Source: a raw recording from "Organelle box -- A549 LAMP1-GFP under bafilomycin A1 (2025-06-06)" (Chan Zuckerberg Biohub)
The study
Live A549 human lung adenocarcinoma cells, GFP-tagged at the endogenous LAMP1 gene (a marker for lysosomes), were given bafilomycin A1 (5 or 50 nM), which blocks lysosomal acidification, or the vehicle DMSO, and imaged on a spinning-disk confocal starting about 3 h or 20 h after treatment.

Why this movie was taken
It is one of 9 fields from well 02, uninfected cells given 5 nM bafilomycin A1 20 h before the first frame. The collection covers two doses and vehicle at two start times; this field was not chosen for what it shows. Top left: LAMP1-GFP. Top right: brightfield, one plane. Bottom left: nuclear stain. Bottom right: merge, GFP green and nuclei magenta. Scale 0.349 µm per pixel. There are only 4 frames, at 20, 21.65, 22.65 and 23.65 h after treatment, so cells can move, divide or detach unseen between them. GFP is a maximum projection that may not span the cells' whole depth. Contrast is fixed, with gamma 0.7, and the brightest parts can saturate. Bleaching, drift and focus are not corrected. Fields of one well may overlap and are not independent replicates.

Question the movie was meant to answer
What do the distribution, size and brightness of LAMP1-GFP structures, and the cells' shape, look like between about 20 and 24 h in 5 nM bafilomycin A1, and do they change?

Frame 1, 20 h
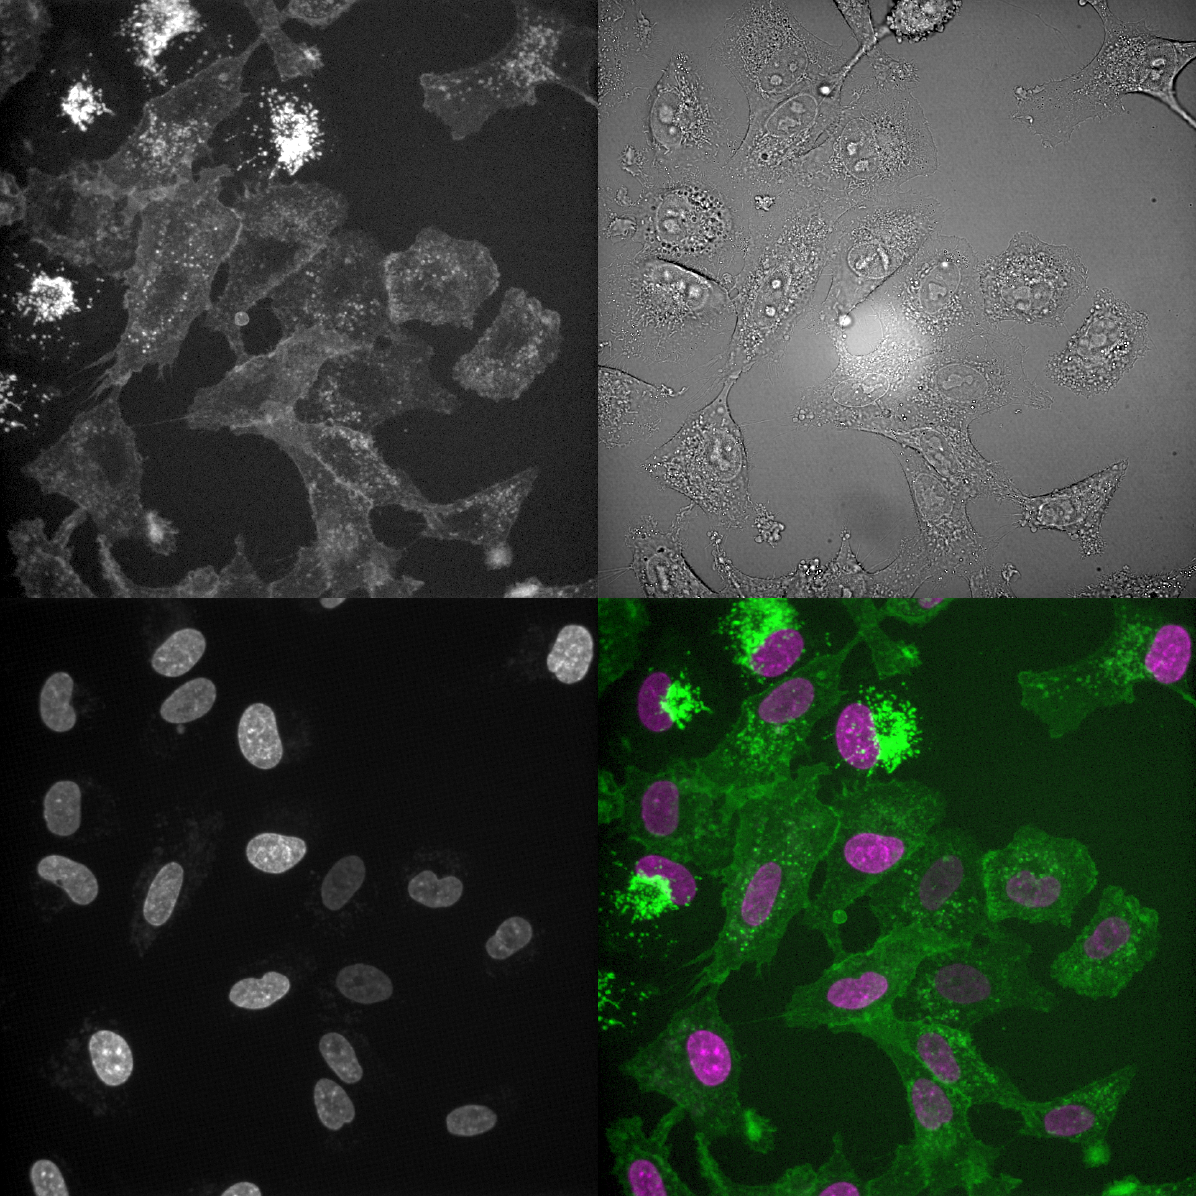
These A549 cells carry GFP on LAMP1, a heavily glycosylated protein of the late endosome and lysosome membrane. New LAMP1 leaves the Golgi and reaches lysosomes directly or by way of the plasma membrane and endocytosis. The V-ATPase normally pumps protons into these organelles so that their hydrolases can work and autophagosome cargo is degraded. Bafilomycin A1 blocks that pump; the experiment asks how the lysosome population looks after a long, low-dose block.

At 20 h the cells fall into two states. Most spread LAMP1 between small scattered puncta and a diffuse signal that traces cell margins and thin protrusions, suggesting a pool on the plasma membrane, fed perhaps by lysosome exocytosis or poor endocytic retrieval. A vehicle field at the same time looks different: its lysosomes stand out as discrete puncta near the nucleus, about six times as bright as the diffuse signal, against about two here, and margins are faint. Scattered puncta with a surface pool therefore probably reflect bafilomycin, though this is one field per condition. A few cells instead pack very bright LAMP1 beside the nucleus, probably around the microtubule-organizing centre, with puncta radiating outward and little margin signal; saturation hides individual lysosomes there. Uneven tag expression or uneven drug response could explain this minority.

Many cells have granular cytoplasm, and one at the left is filled with round vacuoles, yet most remain spread, with smooth-edged interphase nuclei.

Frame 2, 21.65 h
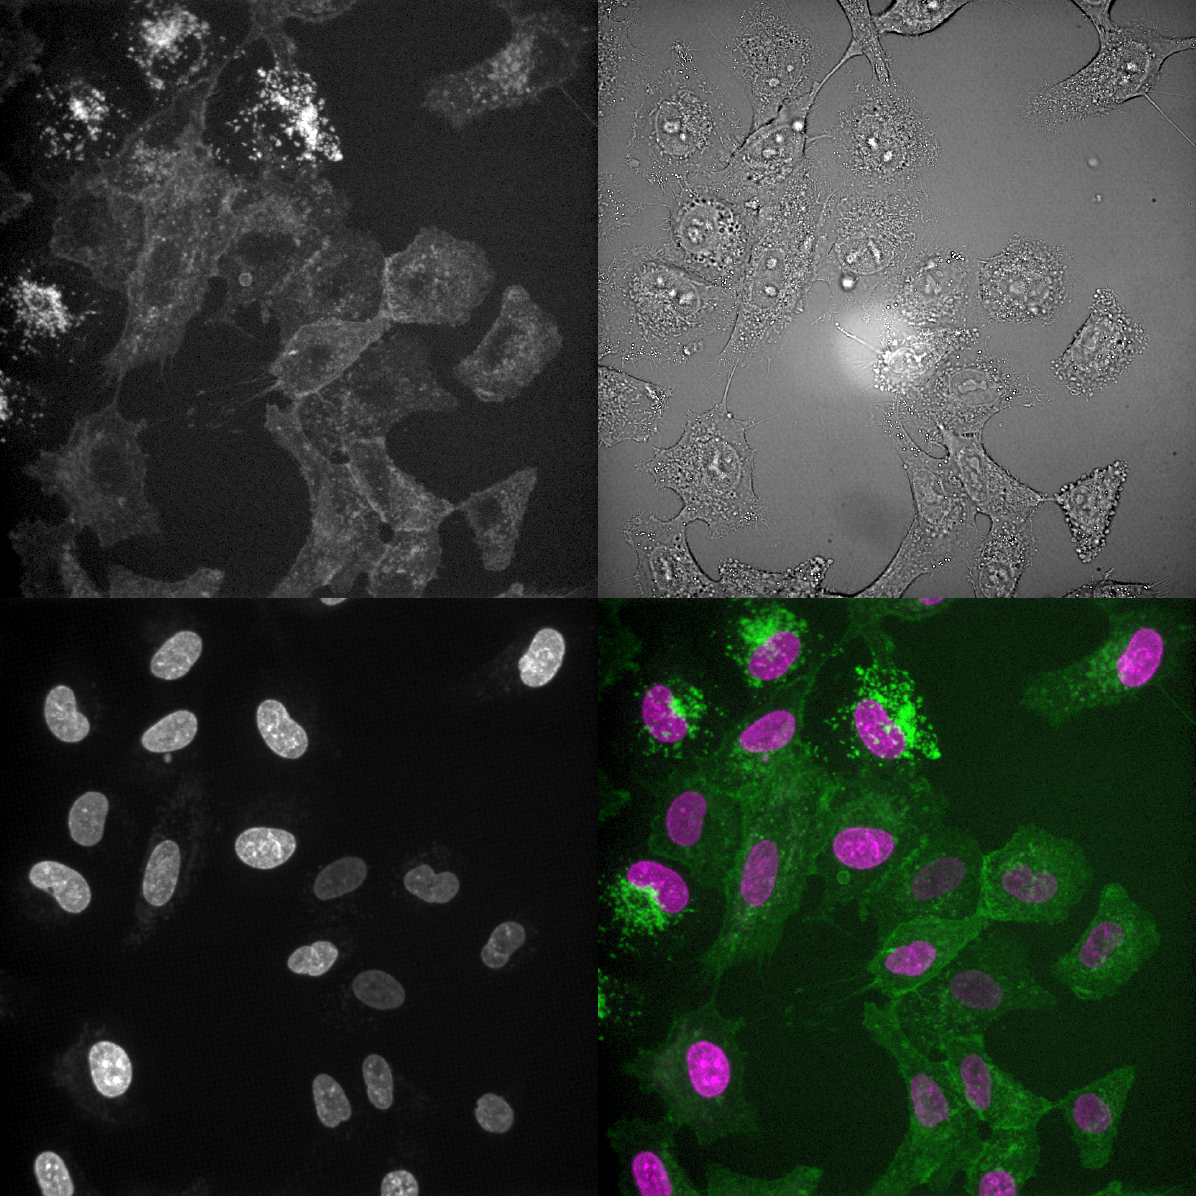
The lysosomes in two of the brightest cells have become less tightly packed. In the cell at the far upper left and the one to its right across a faint neighbour, the compact mass beside the nucleus has loosened into separate puncta spread farther through the cytoplasm, and in the right-hand cell puncta now reach the margin. This could be net kinesin-driven movement outward along microtubules, or flattening and reshaping of the cells; lower saturation also makes single puncta easier to see, but not farther from the core. The third bright cell at the upper edge, partly out of view at 20 h, and the one lower on the left stay comparatively clustered. Remaining clusters sit against indented nuclei, which fits the centrosomal position proposed earlier.

The low-signal cells look dimmer with fewer distinct puncta. A vehicle field dims at least as much over the same interval, so bleaching or focus is the likelier explanation and LAMP1 loss is not shown.

The cells remain motile: a central cell has pulled in its long protrusion, and its nucleus has moved about 22 µm. It trails thin LAMP1-positive retraction fibres, strengthening the case for a plasma-membrane pool. The vacuolated cell persists, and no mitotic or fragmented nuclei are visible.

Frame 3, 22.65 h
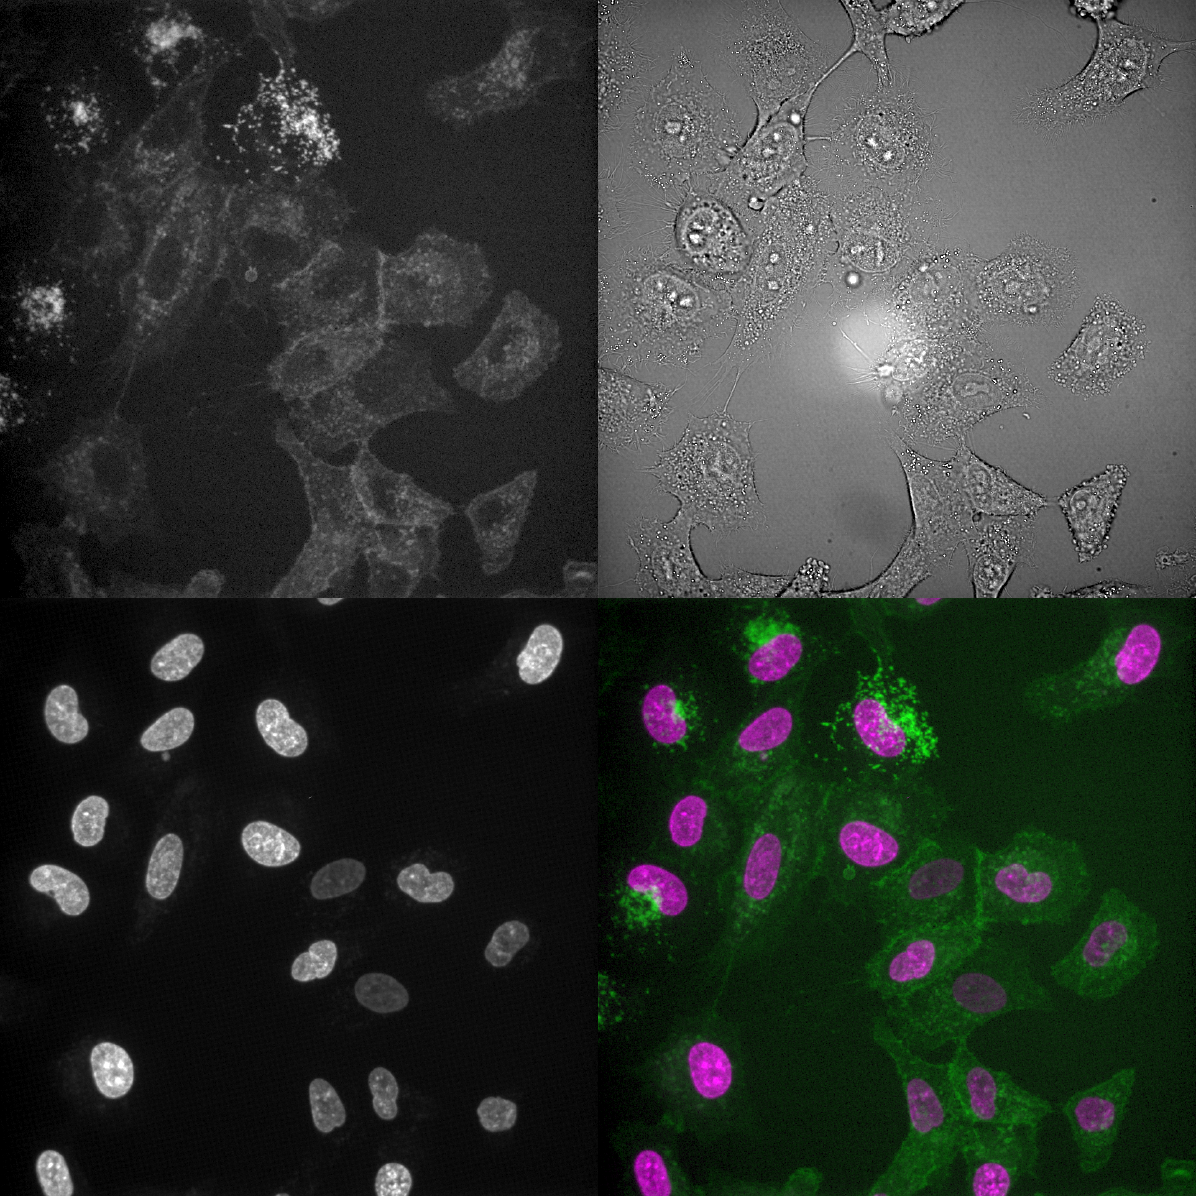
The lysosomes do not keep spreading outward as a shared response. The bright cell with the most dispersed population keeps discrete LAMP1 puncta out toward its margin, while the two bright cells to its left keep a perinuclear core with fewer visible outlying puncta. The earlier loosening therefore looks cell-specific, perhaps reflecting a shifting balance of dynein and kinesin transport or changing cell shape.

LAMP1-GFP is dimmer in both bright and faint cells, while several nuclei stain more strongly and stay sharp. General focus loss is thus a poor explanation, but bleaching or a different GFP depth remains possible, so this does not show lysosome loss.

Cell shape changes more clearly. The vacuolated cell has drawn into a rounder, sharply edged body, probably through contraction or weakened adhesion; its vacuoles show no distinct LAMP1 rims, leaving their identity open. Its nucleus also stains about 1.6 times more strongly than an hour before. The elongated cell beside it narrows to a thin tail. The previously retracted central cell holds its compact outline, its nucleus moving only about 1 µm, while its retraction fibres fade, so its retraction has stopped without respreading. No mitotic or fragmented nuclei are visible.

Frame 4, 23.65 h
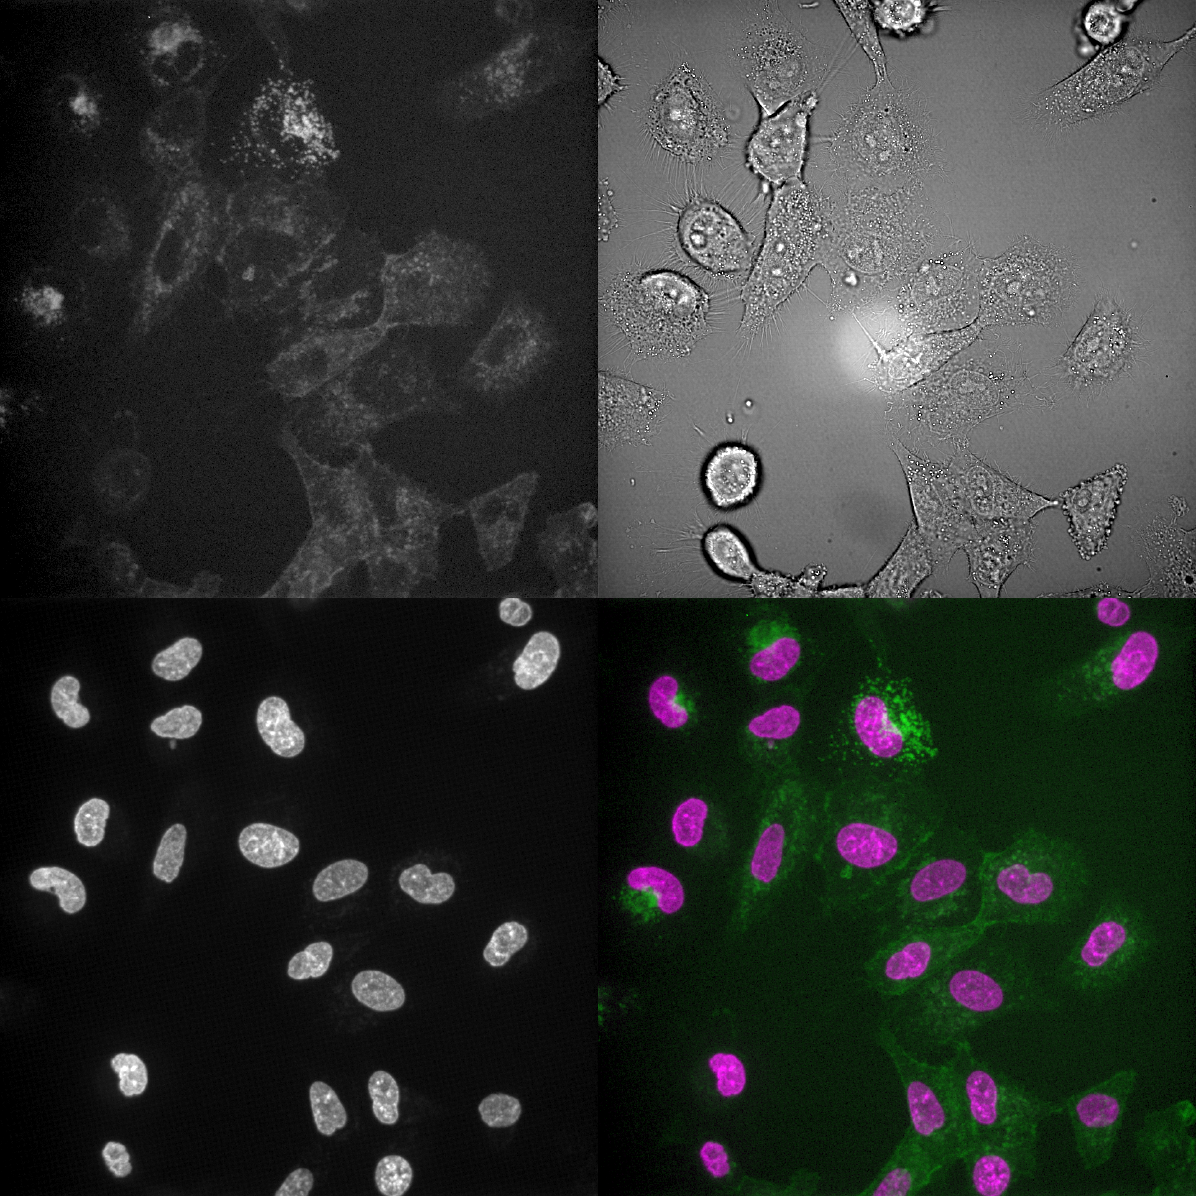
Contraction now spreads through several cells, mainly on the left and at the upper edge. Two spread cells at the lower left have pulled into compact, refractile bodies, and the vacuolated cell and its neighbours narrow, leaving fine retraction fibres where adhesions still hold. This probably reflects actomyosin contraction overtaking weakened adhesion. The contracting cells' nuclei are smaller, by about a third in the upper of the two rounded cells, and often lobed, without condensed mitotic chromosomes or fragments, so this looks like retraction rather than mitosis. Bafilomycin is not required: in a vehicle field imaged on the same schedule most cells had rounded and blebbed by this time, while a 50 nM field stayed mostly spread. Light damage or another imaging stress is therefore a strong candidate, though no unexposed cells test it. Cells at the centre and lower right mostly stay spread.

Lysosome position follows cell shape: the two bright cells at the far left lose most outlying LAMP1 puncta as they draw in and keep a core in the nuclear indentation, while the still-spread bright cell keeps its scattered puncta. Shape change therefore probably explains part of the clustering. LAMP1-GFP dims again, and thicker cells may extend beyond the projected depth, so lysosome loss remains unproven. Four formerly faint nuclei at the centre and right now stain roughly two to three times more strongly, while already bright ones barely change, so dye probably entered or was retained abruptly there.

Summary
Lysosomes are normally acidified by the V-ATPase and positioned by kinesin, which carries them outward along microtubules, and dynein, which brings them back. Bafilomycin A1 blocks the pump, so these cells probably had impaired lysosomal degradation, although no frame measures pH. At 20 h, most cells carried faint LAMP1 puncta plus diffuse signal reaching their margins and protrusions, while a few packed very bright LAMP1 beside the nucleus. By 21.65 h, two bright populations had loosened, and a central cell had retracted, its nucleus moving about 22 µm and LAMP1-positive fibres trailing behind. At 22.65 h, one bright cell kept dispersed puncta while its neighbours kept cores; the vacuolated cell rounded. By 23.65 h, contraction had spread: two lower-left cells became compact and refractile, with smaller, lobed nuclei. The contracting bright cells lost most visible outlying puncta, while the spread one kept them, so shape probably influences lysosome position. LAMP1-GFP dimmed progressively throughout. No mitotic or fragmented nuclei were visible.

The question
The movie answers partly. At 20 h, LAMP1 in most cells is scattered and partly at the surface. A vehicle field has stronger perinuclear puncta and fainter margins, and a 50 nM field resembles this one, so the redistribution is probably drug-related, though only one field per condition was compared at 20 h. Bright cells loosen in part from 20 to 21.65 h, then diverge by 23.65 h. Mean fluorescence falls to about 55% of its starting value, as it does in vehicle, so the dimming is not evidence of a drug effect or lysosome loss. Lysosome size cannot be judged: puncta are near the resolution limit and bright clusters saturate at 20 h. Cell shape changes clearly, with local contraction by 22.65 h and marked rounding at 23.65 h, though many central and lower-right cells remain spread. Vehicle cells round and bleb earlier and more widely, so this contraction cannot be credited to bafilomycin; imaging stress is likelier.

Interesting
1. Two LAMP1 states coexist: bright cells show puncta with little visible margin signal, faint cells more margin signal and weaker puncta. Because vehicle cells also cluster puncta near the nucleus with faint margins, the bright cells may have escaped the drug's redistribution, or may be a differently edited population, since they outshine most vehicle cells. The difference is clear, the cause uncertain. Surface LAMP1 staining, total LAMP1 antibody, a pH-sensitive dye and genotyped single-cell clones, with and without drug, would test it.

2. Nuclei gain stain in abrupt, staggered steps. Four at the centre and right stay faint until 22.65 h, then rise two- to threefold within an hour; others had risen by 21.65 or 22.65 h. Vehicle nuclei also brighten, so this is not specific to bafilomycin. Dye efflux may differ between cells and later fail: about a fifth of cultured A549 cells exclude Hoechst through ABCG2 (PMC5113006), but the dye here is unnamed. The late-staining cells are also among those still spread at the end, which hints that dye load and light together promote contraction; some brightly stained cells stay spread, so the link is weak. I am sure of the rise, not the mechanism. An ABCG2 inhibitor, a fixed-cell DNA stain and fields without dye or light would test it.

3. The vacuolated cell's round vacuoles lack distinct LAMP1 rims and become less evident as it contracts at 23.65 h. They could be macropinosomes, swollen early endosomes or lipid droplets. Confidence is low, from one cell with faint GFP. Dextran uptake, EEA1 and neutral-lipid staining would distinguish them.

